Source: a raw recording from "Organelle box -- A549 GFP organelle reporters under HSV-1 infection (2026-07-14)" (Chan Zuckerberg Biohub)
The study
Live A549 human lung adenocarcinoma cells, each well carrying one GFP-tagged organelle marker, are left uninfected or infected with mCherry-tagged herpes simplex virus 1 (HSV-1) at MOI 3 and imaged every 3 hours on a spinning-disk confocal. The collection allows organelles to be compared with and without infection.

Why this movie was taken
It is one of 16 uninfected control fields for this marker (wells A1, B1); 32 infected fields (wells C1, D1) share its layout and fixed contrast. One field is shown in four panels. Top left: GFP-tagged NCLN, an endoplasmic reticulum marker, maximum projection that may not span the whole cell depth. Top right: label-free phase, one plane. Bottom left: the viral mCherry channel, one plane; no virus was added to this well. Bottom right: Hoechst (DNA), one plane. Seven frames, at 0, 3, 6, 9, 12, 15 and 18 h after virus was added to the infected wells; 0.351 µm per pixel. Cells can move, divide or detach unseen between frames. Fluorescence is shown with gamma 0.7 and bright parts can saturate; bleaching, drift and focus are uncorrected. The field was not chosen for any event.

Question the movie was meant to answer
Without virus, do the ER reporter, cell shape, cell number and nuclei change over 18 h, and how?

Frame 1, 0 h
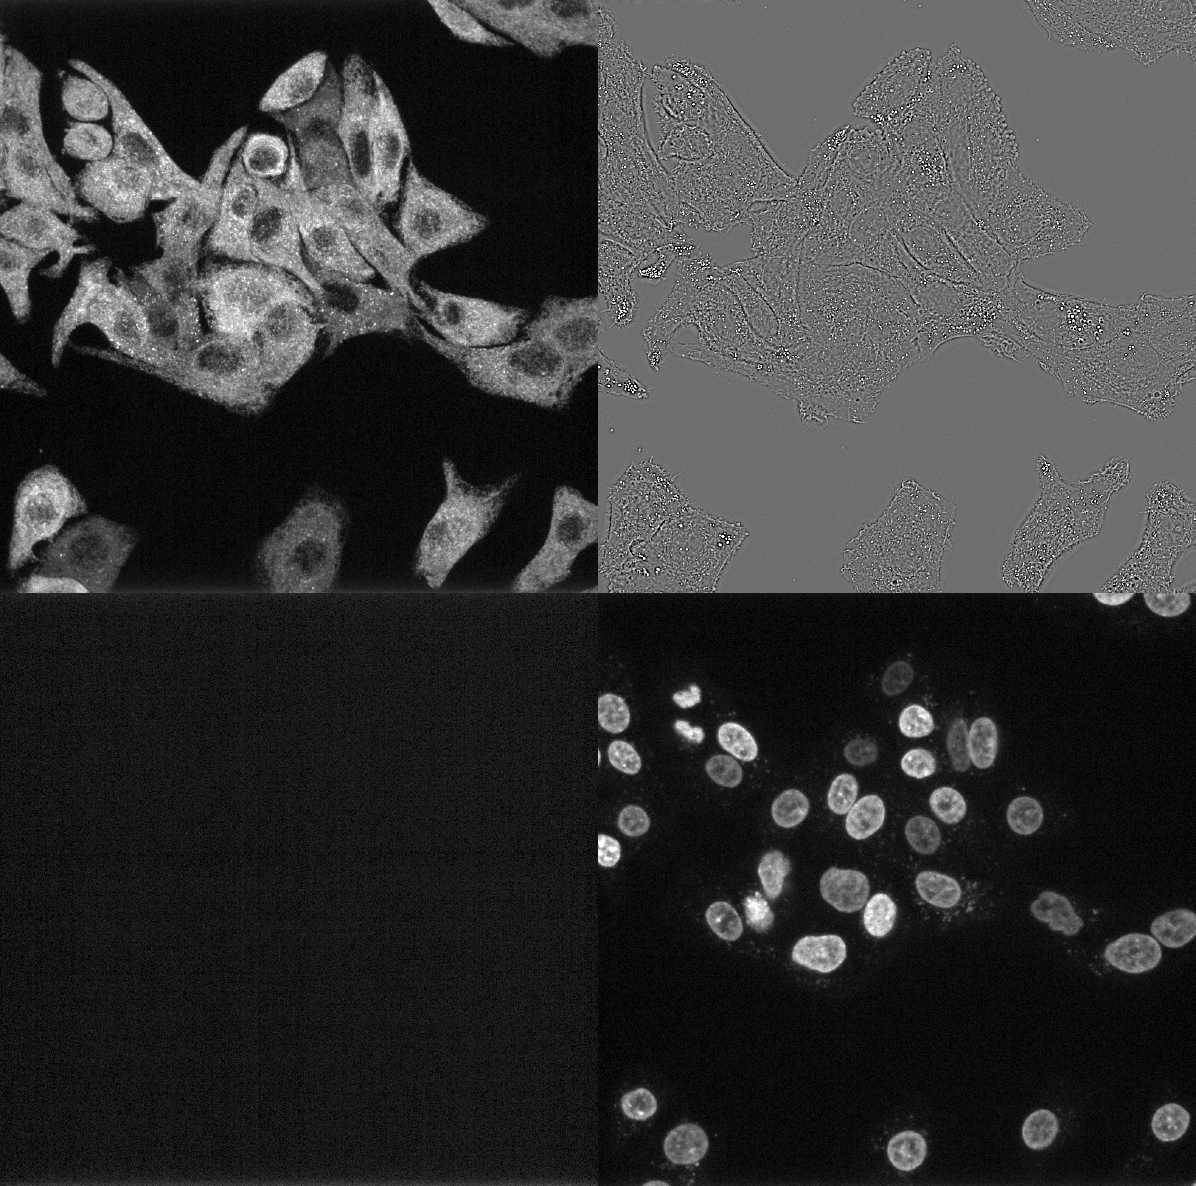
These A549 cells are an epithelial-type lung adenocarcinoma line that spreads, migrates and divides on the substrate. Their GFP tag is on NCLN (nicalin), an ER membrane protein known from other work to belong to the ribosome-bound translocon that assists the insertion of multi-pass membrane proteins (PMC7505659), so its signal reports where ER membrane lies and how much tagged protein each cell holds. HSV-1 replicates in the nucleus and draws on ER for its glycoproteins. This uninfected well shows what growth and time alone do to ER and nuclei.

At the start the culture looks healthy and is proliferating. Most cells form a cohesive island with pointed, spread edges, while others sit apart with open space to grow into. NCLN fills the cytoplasm as a fine mesh and leaves the nuclei darker; its level differs between neighbours, probably from unequal expression. The scattered bright points could be dense ER or other tagged material. Most nuclei, just under forty including those at the edges, are smooth ovals in interphase. At the upper left, two small rounded sisters with compact chromatin are finishing division. An NCLN-poor cell low in the island has a single compact nucleus with bright, clumped chromatin, but the cell has not rounded, so a dense interphase nucleus fits at least as well as early mitosis. One rounded, NCLN-rich cell has only faint DNA signal, so it probably sits above the Hoechst plane. No viral mCherry is detectable, as expected.

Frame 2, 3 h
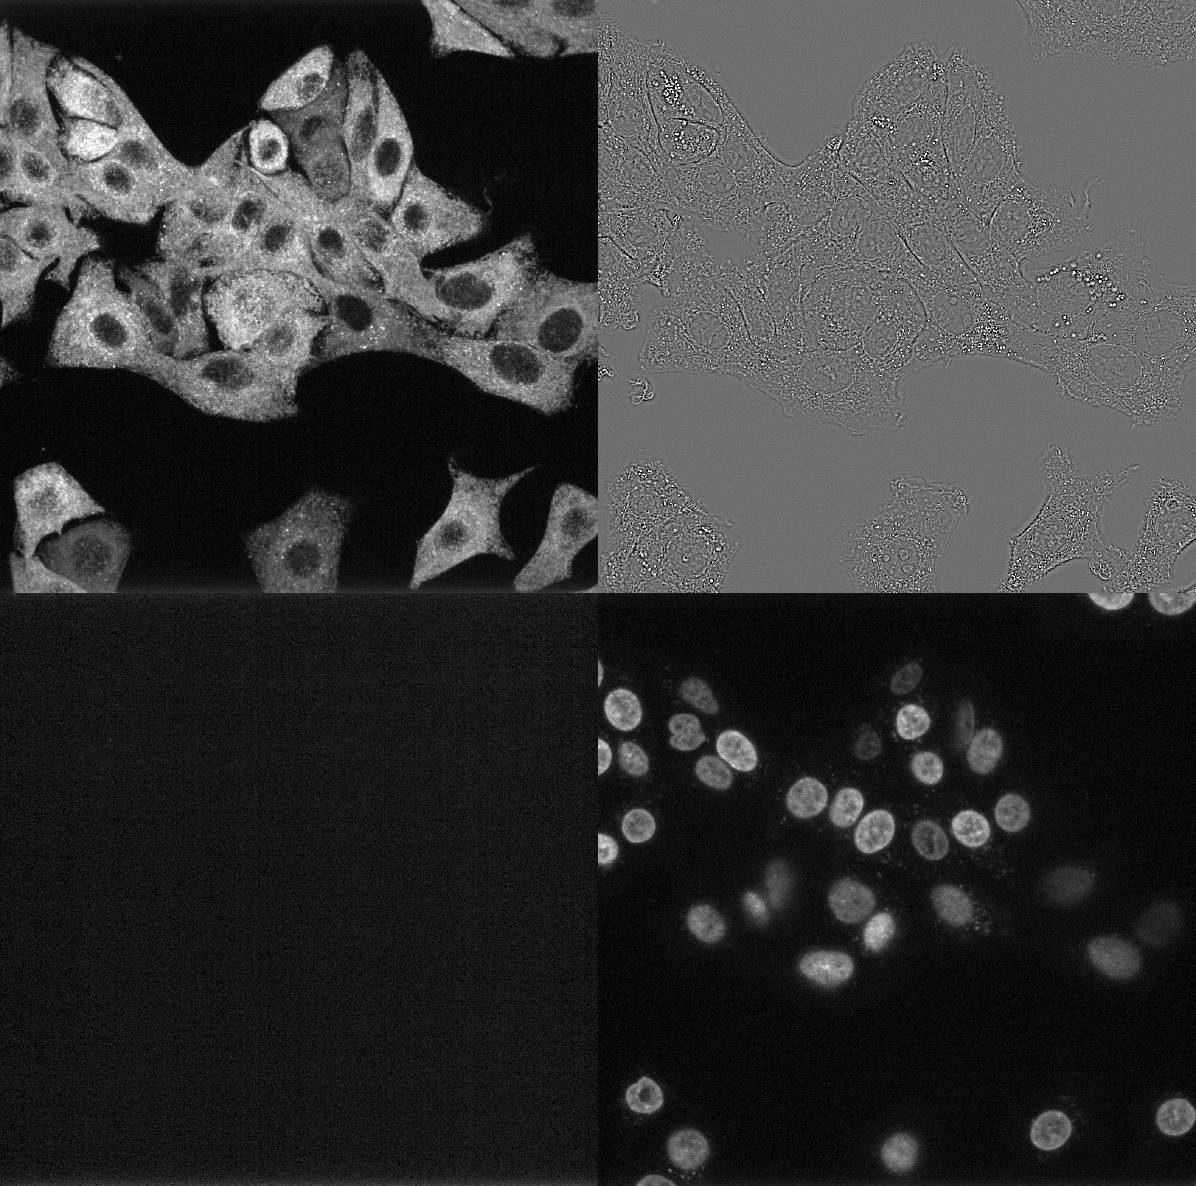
The two sisters have left mitosis: their compact chromatin has opened into interphase-textured nuclei, one notched, and both cells have flattened into NCLN-rich neighbours. Reassembly of the nuclear envelope, to which ER membrane contributes in other cells, probably underlies this. The low NCLN-poor cell with bright, clumped chromatin still has one compact nucleus of about the same area, 100 µm², and no partner, so it has not divided and is probably in interphase.

Elsewhere the cells mainly spread and remodel. The narrow cell at the island's right side has broadened, its nucleus now a larger, rounder oval, and the curved cell at the left has flattened into the space beside it. Smooth concave margins suggest actomyosin tension between adhesions. An isolated cell has extended several pointed processes. The NCLN-rich rounded cell stays rounded, arguing against ordinary mitosis.

NCLN remains a fine, uneven mesh without obvious loss. Nuclei stand out darker in it, possibly from flattening or a shifted focus, which probably also dims DNA at the right. Nuclear number is about unchanged, and viral mCherry remains undetectable.

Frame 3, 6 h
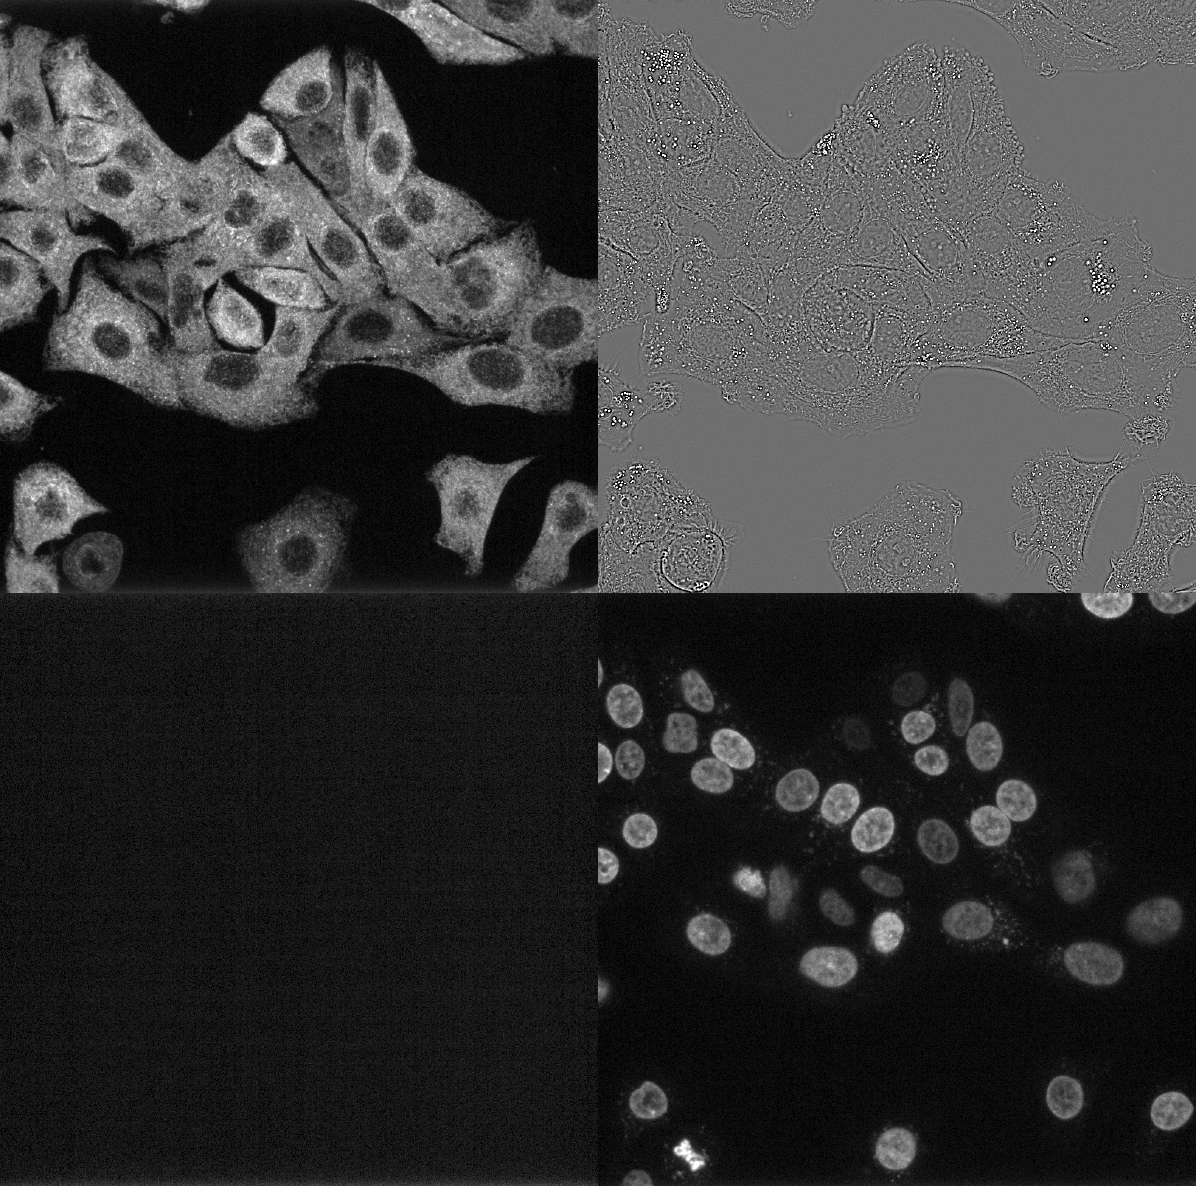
The culture is proliferating: one division has finished unseen since the last frame and another is under way. In the island's centre, the large, rounded, NCLN-rich cell with one big nucleus has been replaced by two compact cells, each with a smaller, dimmer oval nucleus. They are almost certainly its daughters, already back in interphase. Both inherited ample NCLN, and gaps beside them show they have not fully respread.

At the lower left, the NCLN-poor cell has rounded up, trailing what look like retraction fibres, and its chromatin is condensed into a bright, irregular mass, probably prometaphase or metaphase. NCLN surrounds this mass but is excluded from it, consistent with ER being kept off mitotic chromosomes.

The isolated cell has withdrawn several processes, and cells on the right have closed a notch in the island's edge, both signs of active motility. The DNA at the right is brighter again, supporting a focus effect at 3 h. NCLN remains a mesh elsewhere, and viral mCherry remains undetectable.

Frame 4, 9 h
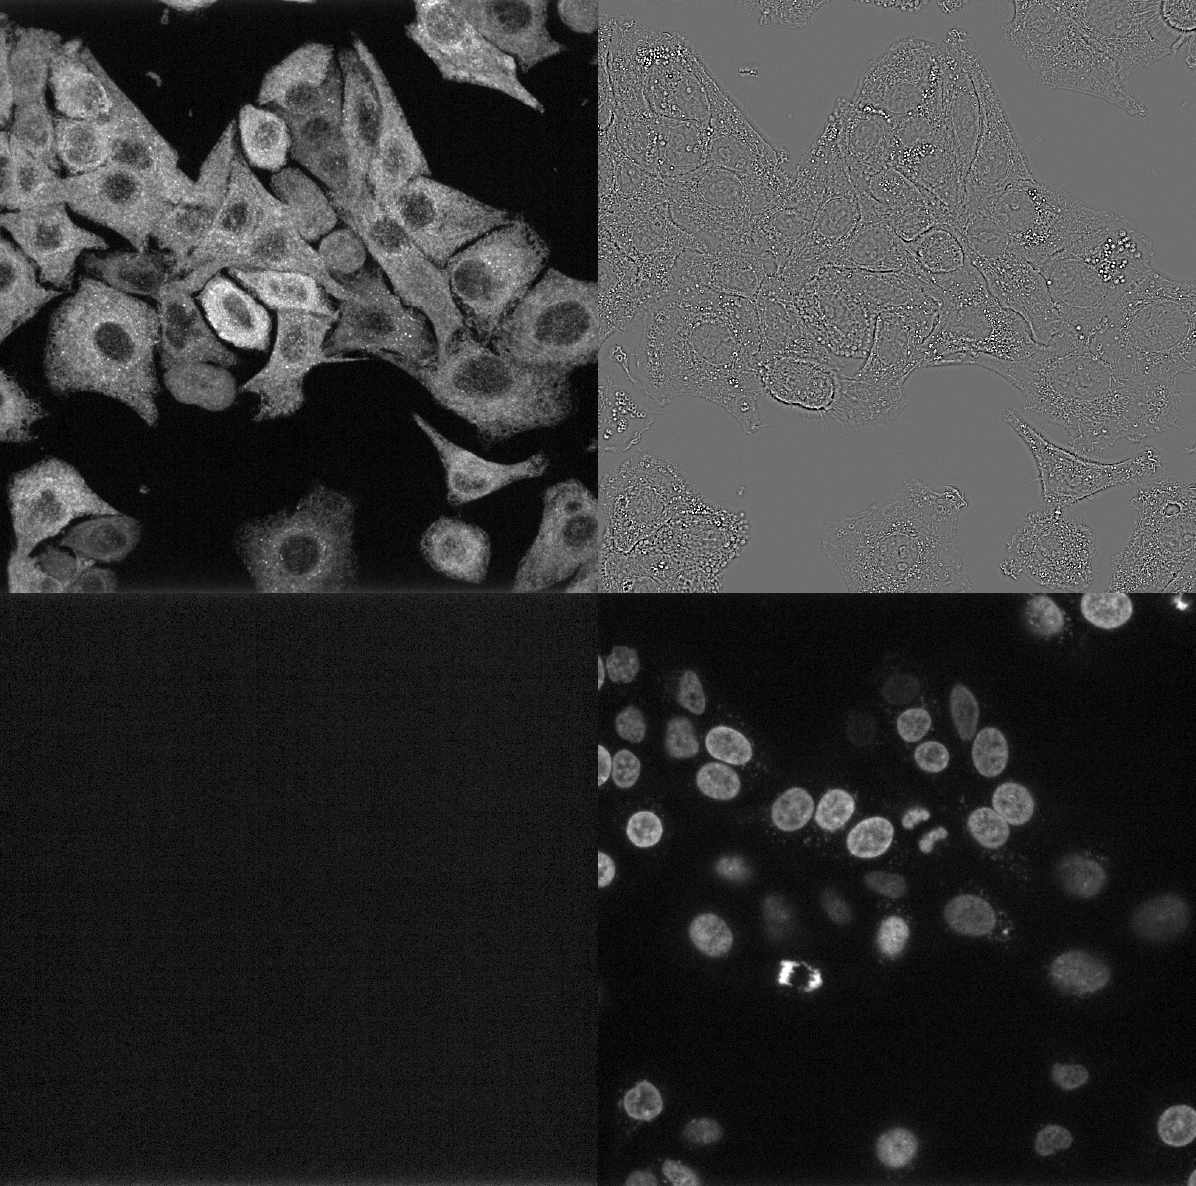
The culture is now dividing briskly, with several cells at different mitotic stages. The broad cell at the island's lower edge has rounded up and is in anaphase: its spindle has parted the chromatids into two bright plates. Its retreat opened space beside the island, and a neighbour now extends a ragged protrusion there. In the island's centre, one interphase cell has become two rounded cells with small, curved, compact chromatin masses, fitting telophase. A rounded cell at the upper right edge also holds condensed chromatin.

Three divisions probably finished unseen. The NCLN-poor mitotic cell has probably given the two NCLN-poor cells now at the lower left, suggesting that low expression is inherited. The isolated cell is now two cells with smaller nuclei, one pointed and one compact, so its process withdrawal at 6 h may have been early rounding rather than motility alone. At the island's upper left, one broad cell with a 170 µm² nucleus has given way to two cells with smaller nuclei of about 110 and 140 µm², and their NCLN now looks smoother over the nuclei, as in cells that have not yet respread.

NCLN persists through division, looking smoother in rounded cells, probably because their ER is stacked in depth. Viral mCherry remains undetectable.

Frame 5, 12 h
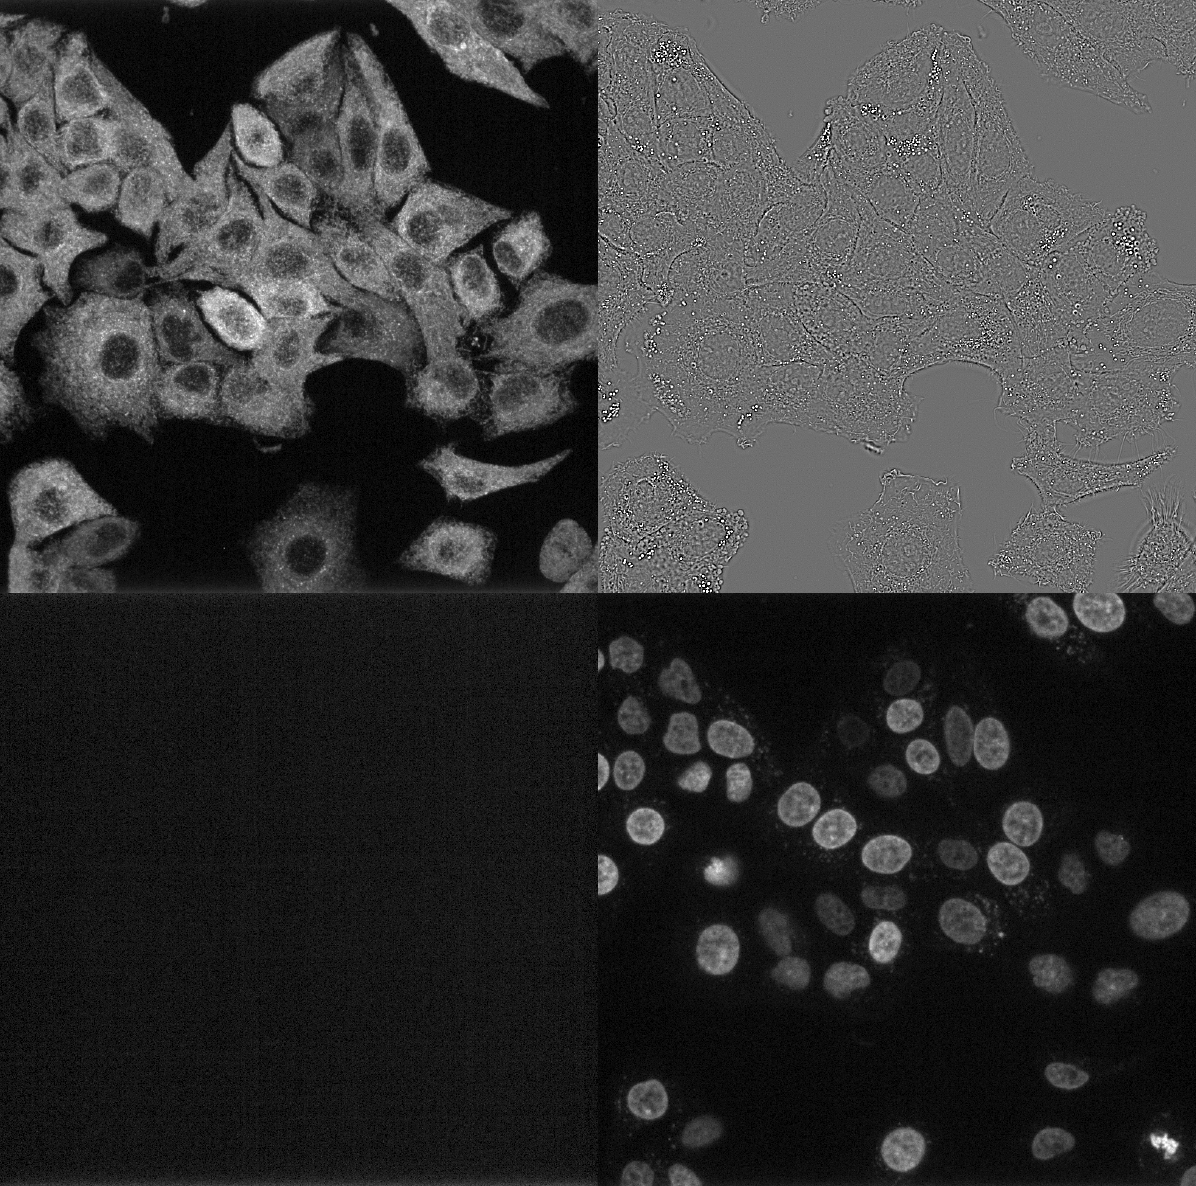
The culture has completed a burst of divisions and its daughters are rebuilding interphase architecture. Both pairs caught dividing at 9 h now have uncondensed nuclei and have respread: the anaphase daughters sit side by side at the island's lower edge, and the telophase daughters have moved apart within the centre. Their NCLN is again a mesh around a darker nucleus, consistent with ER flattening and nuclear envelope reassembly.

Three more divisions probably finished unseen: two broad cells at the island's right and one cell at its upper left have each been replaced by two smaller cells with smaller nuclei. Sister NCLN levels are similar, as expected if ER is shared. About fifty nuclei are now visible, although migration may contribute.

Another cell, at the lower right, has rounded up on retraction fibres with condensed, irregular chromatin, probably prometaphase. An NCLN-poor cell at the island's left has contracted. It is the low cell whose nucleus was bright and clumped at 0 h, and that nucleus has stayed single and compact, at 100 to 120 µm², in every frame, so this is no new condensation; crowding or cell stress fits better than early mitosis. Viral mCherry remains undetectable.

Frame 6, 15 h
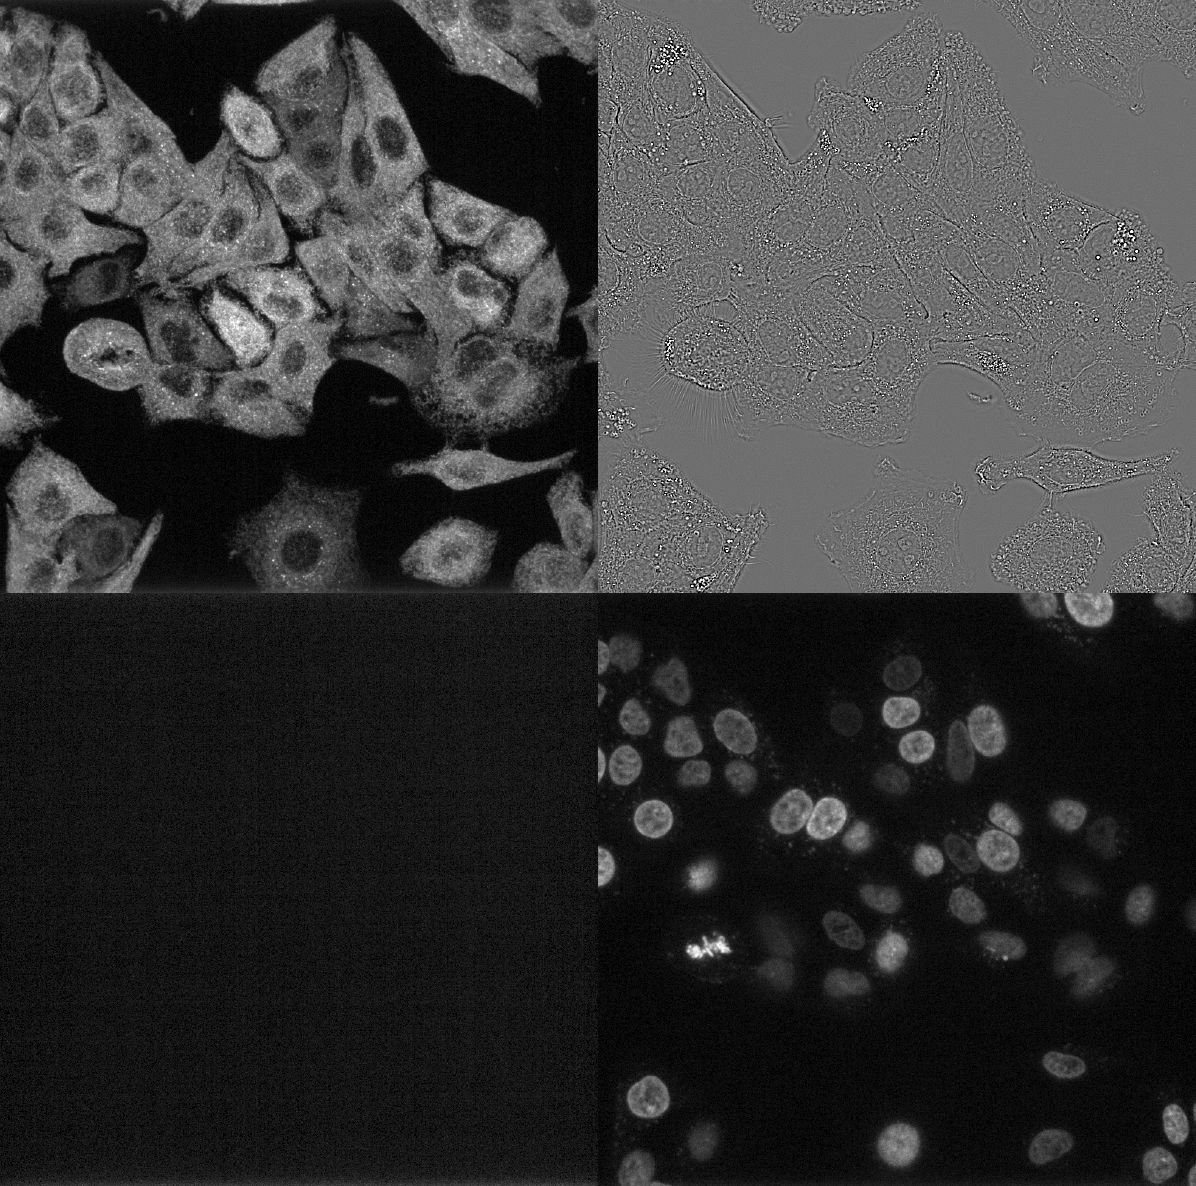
The culture keeps proliferating, with one cell in mitosis and several divisions finished unseen. The broad, large-nucleated cell at the island's lower left has rounded up on a fan of retraction fibres. Its chromosomes form a bright, ragged band, fitting late prometaphase or metaphase. NCLN fills the cytoplasm around this band and is largely excluded from it. The lower-right mitotic cell of 12 h has become two interphase daughters that are respreading.

Four more divisions are likely: a central cell, the NCLN-poor cell above the concave margin, the broad cell on the island's right flank and the large cell at the right edge have each apparently given way to two smaller nuclei. In the central and right-flank cells, parents of about 200 µm² gave nuclei of roughly 95 to 130 µm². The NCLN-poor pair again suggests that low expression is inherited. The contracted NCLN-poor cell at the left keeps its single compact nucleus and has neither rounded nor formed chromosomes.

The two sister cells at the lower right of the island have crowded back together until their nuclei touch, with a lacy ER edge in their thin margin. NCLN per cell area is unchanged since 12 h, though about a fifth below its starting level as the cells have spread over more substrate. Viral mCherry remains undetectable.

